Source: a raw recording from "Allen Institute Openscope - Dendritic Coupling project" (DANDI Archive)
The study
Awake, head-fixed mice, free to run on a wheel, watch a screen while a two-photon mesoscope records two depths of a visual cortical area at once. The project asks whether coupling between apical dendrites and cell bodies depends on how well visual input matches predictions. Mice were habituated to regular patterns that were violated in later sessions.

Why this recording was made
It is one of many in the collection, not chosen for what it shows, and has no violations. Female mouse 655580 (Rbp4-Cre;Camk2a-tTA;Ai93, 108 days old), lateromedial visual area; GCaMP6f in layer 5 pyramidal neurons brightens as calcium rises with activity. Left: nominal depth 19 µm, aimed at apical dendrites. Right: 357 µm, aimed at cell bodies. Bright cells may ghost at the same spot in the other panel. Blank screen 0 to 9.9 s; then Gabor sequences (four 0.3 s images, 0.3 s blank, repeating every 1.5 s) to 50.1 s. Mean running speed per 2.5 s stays between -1 and 2 cm/s. Recorded at 9.5 Hz, 3 raw frames averaged per frame (about 0.3 s), 160 frames. Motion-corrected and denoised by the authors; fixed contrast set separately per panel, gamma 0.7; trimmed and shrunk. Scale not recorded; view may be rotated or mirrored.
Question for this recording: does fluorescence in either plane change over time, and is any change related to the blank screen, the Gabor sequences or running?

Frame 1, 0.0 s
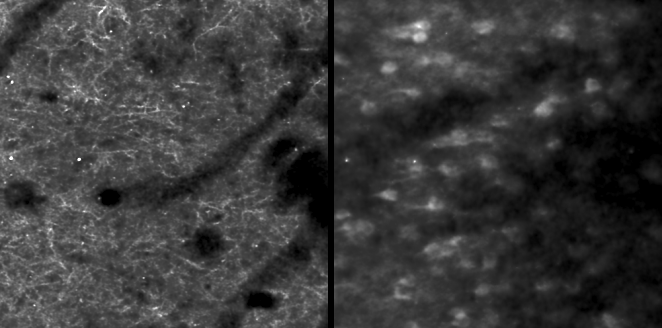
Layer 5 pyramidal neurons span the cortical depth here: a cell body sends an apical dendrite toward the pia, where it branches into a tuft in layer 1. In work elsewhere, somata integrate largely feedforward and local input near the cell body, while tufts receive much long-range feedback, and dendritic calcium spikes or backpropagating action potentials can link the two. GCaMP6f reports the resulting calcium rises, decaying over a few hundred milliseconds, so a 0.3 s frame blurs individual spikes. The experiment will ask whether tufts and somata change as Gabor sequences replace the blank screen.

The superficial plane shows a dense mesh of fine processes, consistent with overlapping tufts from many neurons, interrupted by unlabelled blood vessels. In the deep plane, scattered somata stand out from diffuse neuropil, and some taper into a process lying in the plane, probably an apical dendrite cut obliquely. Somata toward the dark side are dim, perhaps because overlying vessels absorb light.

The mouse is nearly still before a blank screen. Somata differ in brightness, but a single frame cannot separate ongoing activity from expression level or focus, so this is only a baseline. The few compact bright puncta may be autofluorescent deposits rather than active dendrites.

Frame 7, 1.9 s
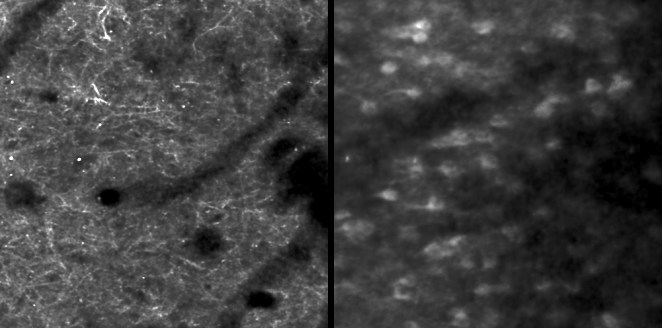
A small set of layer 5 neurons becomes active spontaneously, with the screen still blank and the mouse almost stationary. At first one soma bordering the dim deep region is simply winding down: it starts about twice its resting brightness and loses half of that excess by 1.6 s, as expected if it had fired just before the clip. Then two separate clusters of tuft branches brighten within one frame at 1.9 s. Calcium rising along whole branch segments, rather than at isolated spots, suggests regenerative dendritic events or backpropagating spikes. The clusters may belong to one tuft whose connecting branches lie out of plane, or to two neurons firing together.

In the same frame, a barely visible cell on the dim side of the deep plane brightens beside a steady soma, probably after a burst of spikes. No comparably bright structure lies at its spot in the superficial plane, so it is not a ghost of one. Diffuse signal also rises slightly in both planes, perhaps from neuropil across the network. The shared timing is compatible with tuft-soma coupling, but one coincidence without a traced trunk cannot establish it. This cell's earlier dimness was at least partly low activity, not only vessel shadowing.

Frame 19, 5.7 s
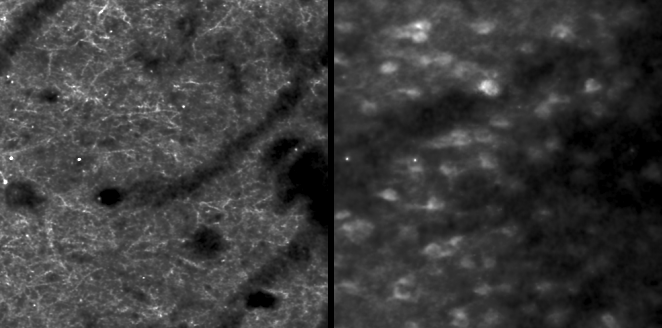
Spontaneous activity passes between sparse, different layer 5 neurons while the screen is blank and the mouse barely moves. The two tuft clusters active at 1.9 s stay bright at 2.2 s and have largely faded by 2.5 s, whereas the soma that brightened with them dims more gradually, to near baseline by about 3.2 s. Thin dendrites, with high surface-to-volume ratios, probably clear calcium faster, although continued somatic spiking could also prolong the signal.

Other tuft segments then light up briefly: one beyond the lower vessel at 2.5 s and two near the earlier clusters at 3.8 s, without an obvious new somatic rise at 3.8 s. Their parent somata may be outside the imaged plane, so this does not show uncoupling. Two deep cells brighten near 3.2 s; the one at the plane's edge fires again at 4.4 s, and another edge soma follows at 4.7 s. At 5.7 s a previously inconspicuous soma becomes the brightest in the deep plane while its neighbours stay steady, probably after a spike burst. A small superficial process at the field edge brightens in the same frame, far from that soma's position, so it is not its ghost; whether the two belong to one neuron cannot be traced.

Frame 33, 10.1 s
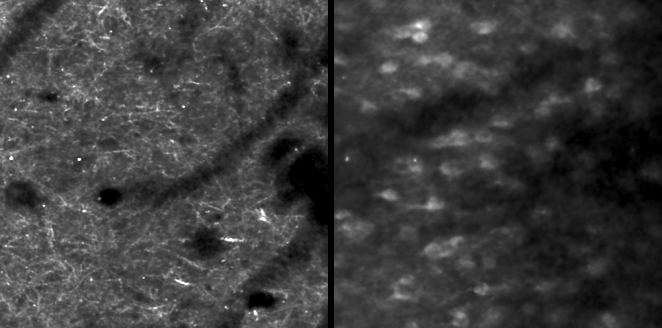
Around the change from blank screen to Gabors at 9.9 s, tuft branches of a few layer 5 neurons fill with calcium, with no comparable somatic rise. Several separate segments below the main vessel are dim at 9.5 s, already carry roughly half to four fifths of their signal in the frame at 9.8 s, and peak at 10.1 s. Whole-segment signals fit regenerative dendritic events or backpropagating spikes, perhaps in one shared tuft; in V1, calcium transients are usually shared across sibling branches of a layer 5 tuft [PMC6974354]. The 9.8 s frame contains little or no time after the first image, and vision and the indicator both add delay. The rise therefore probably began before or at the onset, which weakens a visual explanation, although frame averaging and denoising blur the timing. Similar events had occurred on the blank screen.

Before this, spontaneous activity stayed sparse. The soma active at 5.7 s is dimmer by 6.3 s and near baseline by 7.3 s, as expected if its burst had ended and calcium was being cleared. Another soma, at the edge of the deep plane, flares at 7.9 s and fades by 8.5 s without an obvious tuft event, although its tuft may lie out of view.

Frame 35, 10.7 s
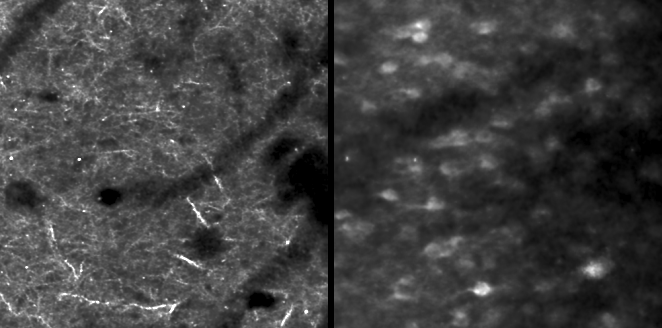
Activity passes to a second, larger set of layer 5 processes during the first Gabor sequence. The segments bright at 10.1 s are roughly half as bright by 10.4 s, while others fill with calcium: a long branch near the lower edge, a forked one beside it, and pieces on either side of the main vessel's lower flank. They stay bright at 10.7 s. Nearly simultaneous filling along long branches fits widespread dendritic spikes or backpropagating bursts better than isolated synaptic inputs. The rest of the mesh and the deep neuropil rise only slightly, together in both planes, which could be weak activity across the network; it is far too small to explain the branches.

At 10.4 s a soma in the dim deep region also flares and, like the branches, is still bright at 10.7 s, compatible with tuft-soma coupling, though no trunk links them. Another soma begins to rise at 10.4 s and is clearly bright at 10.7 s, when no comparable new tuft set appears. Neither has a comparably bright match superficially, so neither is a ghost of one.

The changing sets could reflect preferences for successive images, but one sequence cannot separate this from spontaneous turnover. The mouse remains nearly still, so running is an unlikely driver.

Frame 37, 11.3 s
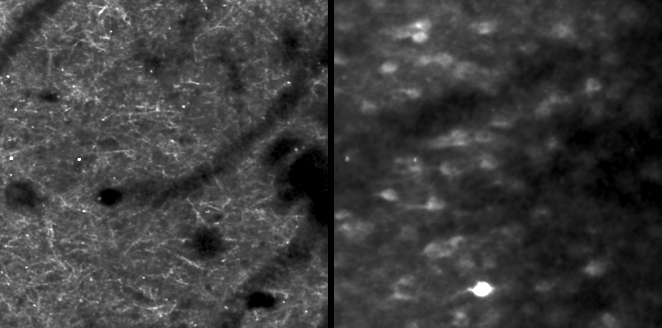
One layer 5 neuron now fires strongly while the dendritic event above it dies away. The soma that was brightening at 10.7 s saturates the display at 11.0 s and stays saturated at 11.3 s, and the process leaving it brightens too, so calcium is also rising in a proximal dendrite. A prolonged burst is the likely cause. Clipping hides whether calcium is still climbing. Superficially the same spot brightens only faintly, by a few per cent of the somatic signal, so the soma is the source and the faint patch is probably its ghost.

The tuft branches lose most of their signal by 11.0 s and only traces remain at 11.3 s. The soma that flared with them at 10.4 s also declines, though more slowly, keeping that pair compatible with coupling. The strongly active neuron has no new tuft partner: its tuft may lie out of view, or its spikes may not be invading it.

Its rise spans the later Gabor images and its signal lasts into the blank, but indicator decay and a single sequence leave stimulus drive unproven.

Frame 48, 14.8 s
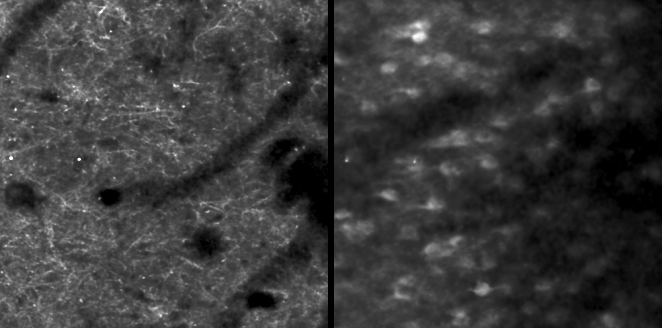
The strongly active layer 5 neuron fires again rather than simply winding down. Its soma dims through 12.0 and 12.3 s, brightens sharply again at 12.6 s, is most saturated at 12.9 to 13.2 s, then fades through 14.2 s to a modest level at 14.8 s. The process leaving it brightens a second time as well. Calcium clearance alone cannot produce that second rise, so a renewed burst is likely. It begins late in the second Gabor sequence, as the first rise did in sequence one, but the third sequence brings no comparable late rise. Strict locking to one image is therefore unsupported; adaptation, variable responses or spontaneous bursting all fit.

The soma that flared at 10.4 s keeps fading to near rest by 14.8 s, and most neighbours stay steady. In the tufts only a short segment beyond the lower vessel flickers at about 12.0 to 12.3 s, where one had lit up on the blank screen. No branch fills as this neuron bursts a second time, or at 14.8 s. Either the burst does not invade the visible tufts or its tuft lies out of view. The mouse stays nearly still, so running is an unlikely cause.

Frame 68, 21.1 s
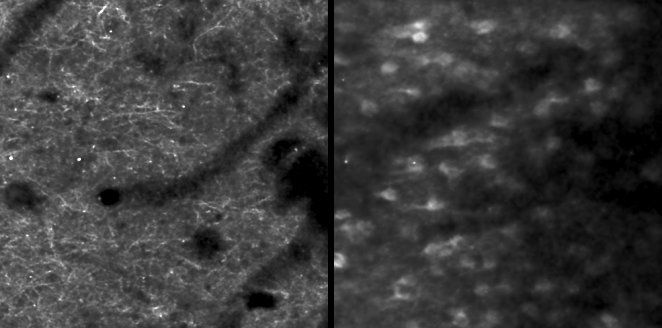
The previously bursting layer 5 neuron returns to rest, and other cells take its place one at a time. The burster's soma is near rest by about 15.4 s and has not rebounded by 21.1 s. A decline without a second rise fits calcium clearance after firing stops, and the lack of renewal despite several more sequences weakens the case for reliable stimulus drive.

As it fades, a soma at the edge of the deep plane flares at 15.4 s. Its close neighbour then bursts alone at 17.7 s, in the sixth sequence, and is almost back to rest by 18.3 s, just as the edge soma flares again. Neighbours thus fire separately, and the edge cell fires twice in sequences four and six but not in between. At 21.1 s, in the eighth sequence, another edge soma turns bright, having been inconspicuous at 20.2 s, probably after a fresh spike burst. Its ring shape fits GCaMP6f being largely excluded from the nucleus. Motion could add to signals at the edge, but the field does not shift. Single events cannot establish a response.

The tuft mesh shows no whole-branch filling in this stretch, and most other somata hold level, so activity stays sparse. Running is still near zero.

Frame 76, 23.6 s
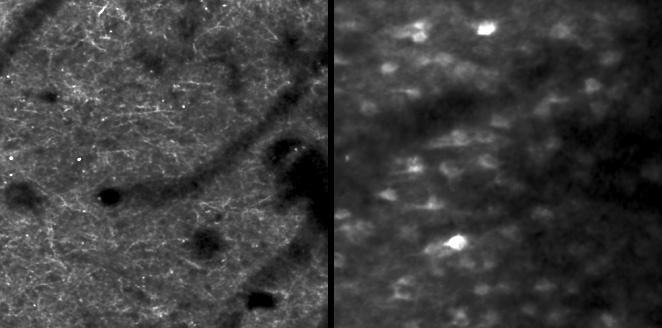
Layer 5 somata now fire in quick succession, making this the densest run of somatic activity since the burster went quiet, while the tufts stay largely at rest. At 22.7 s, during the ninth sequence, a soma and the thin process beside it brighten; they stay bright at 23.3 s and are fading by 23.6 s. A second cell flares only briefly at 22.7 s. Another soma saturates by 23.3 s, and at 23.6 s, early in the tenth sequence, a different one jumps to saturation within a frame while the cell touching it barely changes. Such sharp, cell-by-cell rises suggest separate spike bursts rather than a focus shift.

None has a matching superficial shape. Tuft segments show no comparable filling, so these spikes may not be invading the visible tufts, or those tufts may lie out of view. Staggered onsets argue against a shared visual response, and the mouse stays nearly still. The edge soma of 21.1 s drops sharply by 21.4 s, so its event was brief, or partly motion at the field edge.

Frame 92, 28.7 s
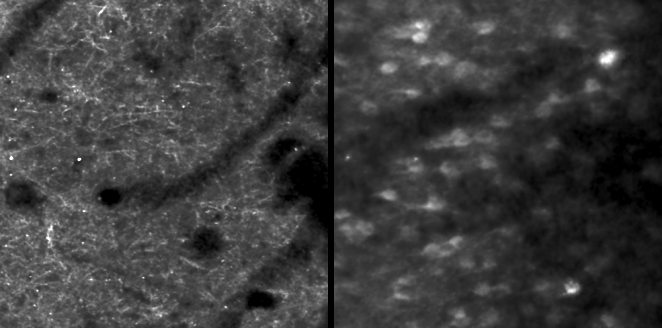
Layer 5 activity keeps moving between single neurons, and at 28.7 s a tuft branch joins in. The two somata saturated at 23.6 s are much dimmer by 24.6 s and close to resting level by 26.2 s, with no second rise, so calcium is probably being cleared after brief bursts. As they fade, two distant cells, one of them mottled, peak together at 24.3 s and are mostly dim by 25.5 s. Two neighbours then fire in turn: a soma at the field edge is bright at 26.2 s, and the ring-shaped cell beside it, which had burst at 17.7 s, at 27.1 s, after the first has faded. Both are dim by 27.7 s, arguing for separate short bursts.

At 28.7 s, during the thirteenth sequence, two distant somata and one short tuft branch are bright together. Calcium fills that branch while the mesh around it changes little, but no trunk links it to either soma. The branch lies where part of the forked set filled at 10.4 s, so the same dendrite has probably fired again. One of the somata also peaked at 24.3 s, at the end of the tenth sequence, yet not in the sequences between, so reliable stimulus locking remains unsupported. Running stays near zero.

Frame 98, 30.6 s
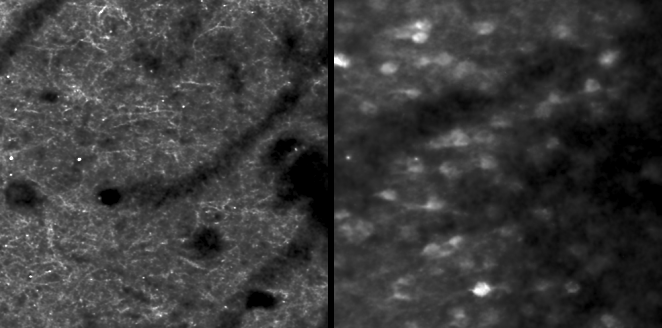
Activity in layer 5 passes again to different cells, and an earlier burster returns. The tuft branch and both distant somata stay bright through 29.0 s. The branch then loses most of its signal within one frame, while the lower soma takes until about 29.9 s to approach rest and the other is still raised at 30.6 s. This again fits faster calcium clearance in thin dendrites, or spiking that ended at different times. The shared timing remains compatible with coupling but does not assign the branch to either cell. Two other somata flare weakly and briefly at 29.6 to 29.9 s.

At 30.6 s, near the end of the fourteenth sequence, the neuron that burst at 11.0 and 12.9 s jumps to saturation after some 15 s near rest, with thin processes visible beside it, and another cell lights up at the plane's edge. Their neighbours hold level, suggesting separate spike bursts, although motion could add to the edge signal. No tuft branch fills with them; only a row of puncta begins to brighten faintly. The pair may share input or coincide by chance; one pairing cannot show stimulus drive, and running stays near zero.

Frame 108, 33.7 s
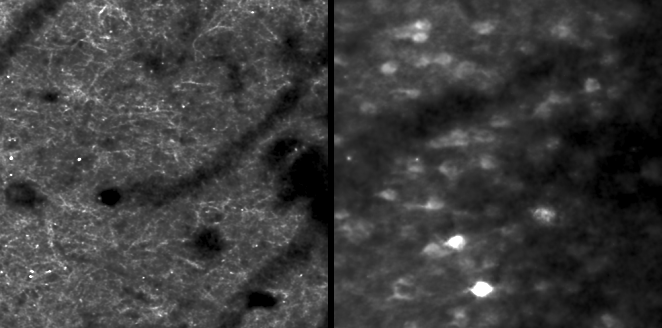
Three layer 5 neurons become active almost together at 33.4 to 33.7 s, and all three have fired before. One is the soma that saturated at 30.6 s: it falls through 31.5 s to a modest level by 32.2 s, rises partly at 32.5 to 32.8 s, then saturates again by 33.7 s. As calcium clearance cannot brighten a cell, these are probably further spike bursts. The member of a touching pair that saturated at 23.6 s saturates again, and the mottled soma of 24.3 s brightens. The pair's other member had flared alone at 31.5 s and was dim by 32.2 s, so each cell fires its own short burst despite their contact.

The repeating neuron is active late in sequences fourteen and sixteen but not freshly in fifteen, so reliable locking is unsupported. Shared input or chance could align the three cells.

Two processes behave differently in the superficial plane. Rows of regularly spaced puncta, far apart, brighten slowly together from about 31 s and stay bright at 33.7 s, which suggests varicose axons firing for seconds rather than tuft dendrites; layer 5 axons do reach layer 1 in motor cortex [PMC6086213]. Several short tuft segments also light for a frame or two at 32.8 s, before the three somata peak. Running stays near zero.

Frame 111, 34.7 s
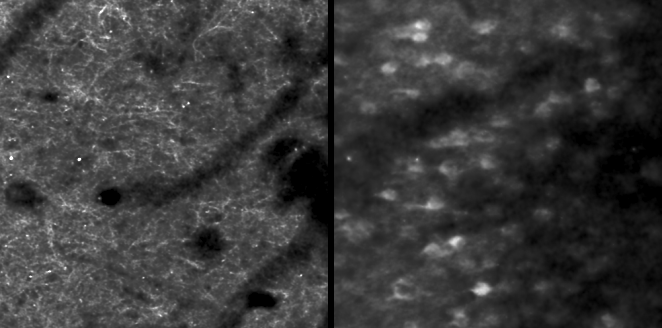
The three layer 5 neurons that became active together at 33.7 s now wind down, and no new strong burst takes over. The mottled soma loses much of its signal by 34.0 s and is close to rest by 34.7 s. The two saturated somata stay clipped at 34.0 s, then fall steadily to a modest level by 34.7 s. Without any rebound, this fits calcium clearance after the bursts stopped. The mottled cell probably fired fewer spikes and so had less calcium to clear, while clipping hides when the other two began to decline. The touching partner stays low, and one other soma flares weakly for a single frame at 34.4 s.

Superficially, the rows of puncta fade gradually over the whole second, keeping about half their signal at 34.4 s while the mesh holds. Their change shows active processes rather than autofluorescent deposits, and so slow a decline suggests firing that tapers off, or slow clearance in axonal varicosities. No whole branch fills.

The decay runs through the blank and into the seventeenth sequence, whose first images evoke no obvious strong response. Running stays near zero.

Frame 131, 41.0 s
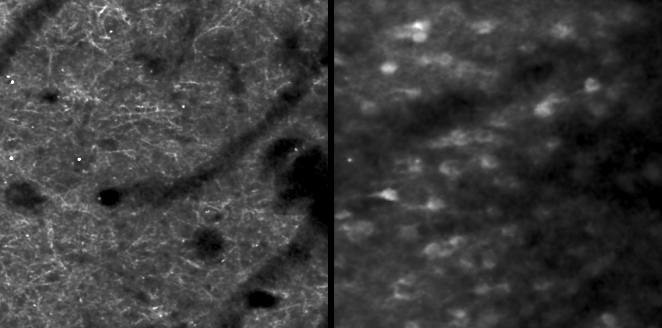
One strong somatic burst dominates this otherwise sparse stretch of layer 5 activity. The two neurons still fading at 34.7 s are close to rest by 36.9 s without rebounding, so calcium clearance has finished. A ring-shaped soma brightens at 35.6 s and is dim by 36.9 s, probably after only a few spikes. By 36.9 s another soma, unremarkable at 35.6 s, saturates, then declines steadily through 37.8 and 38.8 s to near rest by 39.7 s. This decline over nearly three seconds fits a large calcium load being cleared.

A soma with a tapering process then flares for about a frame at 39.7 s and falls back to a modest level by 40.3 s, so it probably fired a short burst. By 41.0 s the soma bordering the dim region that was fading as the clip began brightens again. Their neighbours stay level, so a focus shift is unlikely.

No tuft branch fills visibly, even around the strongest burst, which leaves only a faint superficial patch at its own position, probably a ghost; that cell's tuft may lie out of view. Different cells fire around different sequences, so stimulus locking remains unsupported; running stays near zero.

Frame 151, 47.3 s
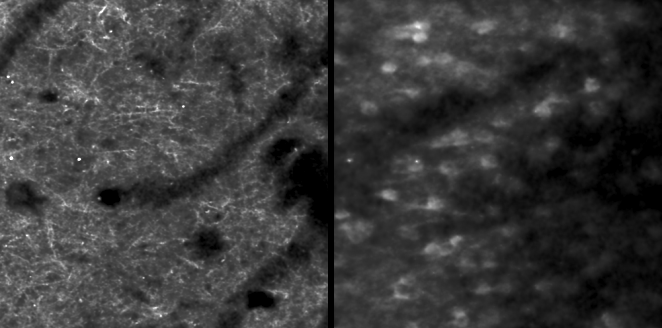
One layer 5 neuron escalates into a strong burst, others fire briefly, and the population then goes quiet. The soma with a tapering process climbs from 41.3 s and is fully saturated by 41.9 s along with that process, so calcium has risen in its proximal dendrite too. By 43.2 s the process has dimmed while the soma is still bright. This within-cell difference fits faster clearance in thin dendrites, though clipping exaggerates the soma's persistence. The ring-shaped soma nearby, already seen bursting at 17.7 and 27.1 s, is bright at 41.9 s and nearly at rest by 43.2 s. Its edge neighbour fires alone at 43.5 s, again separately.

A weak superficial patch almost above the bursting soma at 42.2 s may be its ghost or a dendrite. A tuft branch at the plane's edge is bright only at 42.9 to 43.2 s, after the burst peaked, so a direct link to it is doubtful. By 44.1 s one member of a touching pair saturates while its partner stays level; it is dim by 45.1 s.

From 45.1 to 47.3 s no new cell or branch flares despite continuing sequences, which argues against reliable responses in this field. The soma that fired at 41.0 to 41.3 s stays slightly raised throughout. Running stays near zero.

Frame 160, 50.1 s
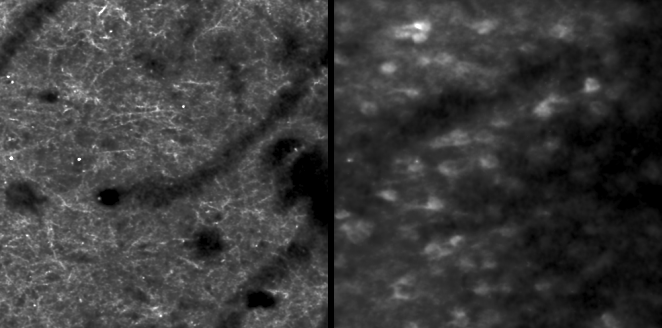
The lull ends as two layer 5 neurons fire separate, short bursts. The soma bordering the dim region, with a process leaving it, is level through 48.2 s, brightens at 48.5 s, saturates at 48.9 s and is still bright at 49.2 s. It then fades but remains somewhat raised at 50.1 s, as expected if spiking stopped and calcium was still being cleared. One cell of a touching pair is bright from 48.9 s and still clipped at 49.2 s, while its partner changes less. It falls sharply by 49.8 s but remains slightly raised. A third soma brightens modestly at 49.5 to 49.8 s.

The two main rises begin late in sequence twenty-six and near the start of twenty-seven, so they do not look like a common response to one image. No tuft branch fills, though these cells' tufts may lie out of view.

Over the recording, both planes change through sparse, shifting events, seen on the blank screen as well as during Gabors. Forty-three somatic onsets during the Gabors fall about evenly across the 1.5 s cycle, which rules against strong common locking of the population but not against weak tuning or different phases in different cells. The near-still mouse leaves running effects untested.

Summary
Layer 5 pyramidal neurons extend apical dendrites toward tufts in layer 1. GCaMP6f reports calcium, mainly from spikes in somata and from backpropagating or local dendritic events in tufts. Activity was sparse and passed between cells. On the blank screen, two tuft clusters and one soma brightened together at 1.9 s, and other cells and short tuft segments flared by 7.9 s. Tuft segments were filling by 9.8 s, as the screen changed, and peaked at 10.1 s; a larger set, with one soma, followed at 10.4 to 10.7 s. Another soma saturated from 11.0 s, rebounded to saturation by 12.9 s and was near rest by 15.4 s. Neighbouring cells fired in turn at 15.4 to 18.3 s. Several somata burst at 22.7 to 24.3 s, three were bright together at 33.7 s, and strong single bursts followed at 36.9 and 41.9 s. From 45.1 to 47.3 s the field was quiet before short bursts at 48.5 to 49.8 s. After 11 s tuft events were few: one branch at 28.7 s, brief segments at 32.8 s and another branch at 42.9 s. At 50.1 s the mesh and most somata resembled 0.0 s, so these were transient events on a stable baseline.

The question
The movie answers partly. Fluorescence clearly changes in both planes: tuft branches at 1.9 and 9.8 to 10.7 s, somata at 5.7, 23.6 and 33.7 s. A link to the stimulus is not shown. Events also occur on the blank screen, the first tuft segments were already rising in the frame that straddles the first onset, and somatic onsets spread about evenly over the 1.5 s cycle. The lull at 45.1 to 47.3 s spans ongoing sequences. Weak or cell-specific tuning could still emerge from trial averaging, and the blank period is short for comparing rates. Running cannot be tested because the mouse stays nearly still. Tuft-soma coupling is also unresolved: somata rose with tuft sets at 1.9 and 10.4 s, but no trunk is traced and most strong somatic bursts had no visible tuft event.

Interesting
First, the most widespread tuft filling, at 10.4 to 10.7 s, comes half a second after the change from blank to Gabors and does not recur on that scale. It could be an onset or arousal response, or chance. Against an onset response, a first set of segments was rising by 9.8 s, and in three other recordings with the same transition, one from this mouse the day before, the largest tuft event came several seconds or more after it. Confidence is low; repeated transitions with pupil tracking would test it.

Second, somata at the same positions burst repeatedly: one from 10.7 to 13 s, at 30.6 and at 33.7 s, another at 23.6 and 33.7 s while its touching partner fired separately at 31.5 and 44.1 s, and a mottled cell at 24.3 and 33.7 s. A few cells may be especially burst-prone, with contact not imposing synchrony. The recurrence is fairly certain, its cause is not. Longer recordings with event-rate statistics and patch recordings could separate excitability from input.

Third, distant rows of superficial puncta brightened slowly together from about 31 s and faded by 35 s, unlike tuft branches, which usually fade within a second. They might be varicose axons of layer 5 cells, which reach layer 1 in motor cortex [PMC6086213]. Identity is uncertain; fast volumetric imaging with a structural label, or soma-targeted GCaMP as a control, would help. Strong somata also leave a ghost of a few per cent in the superficial panel, too faint to mimic the tuft branches.

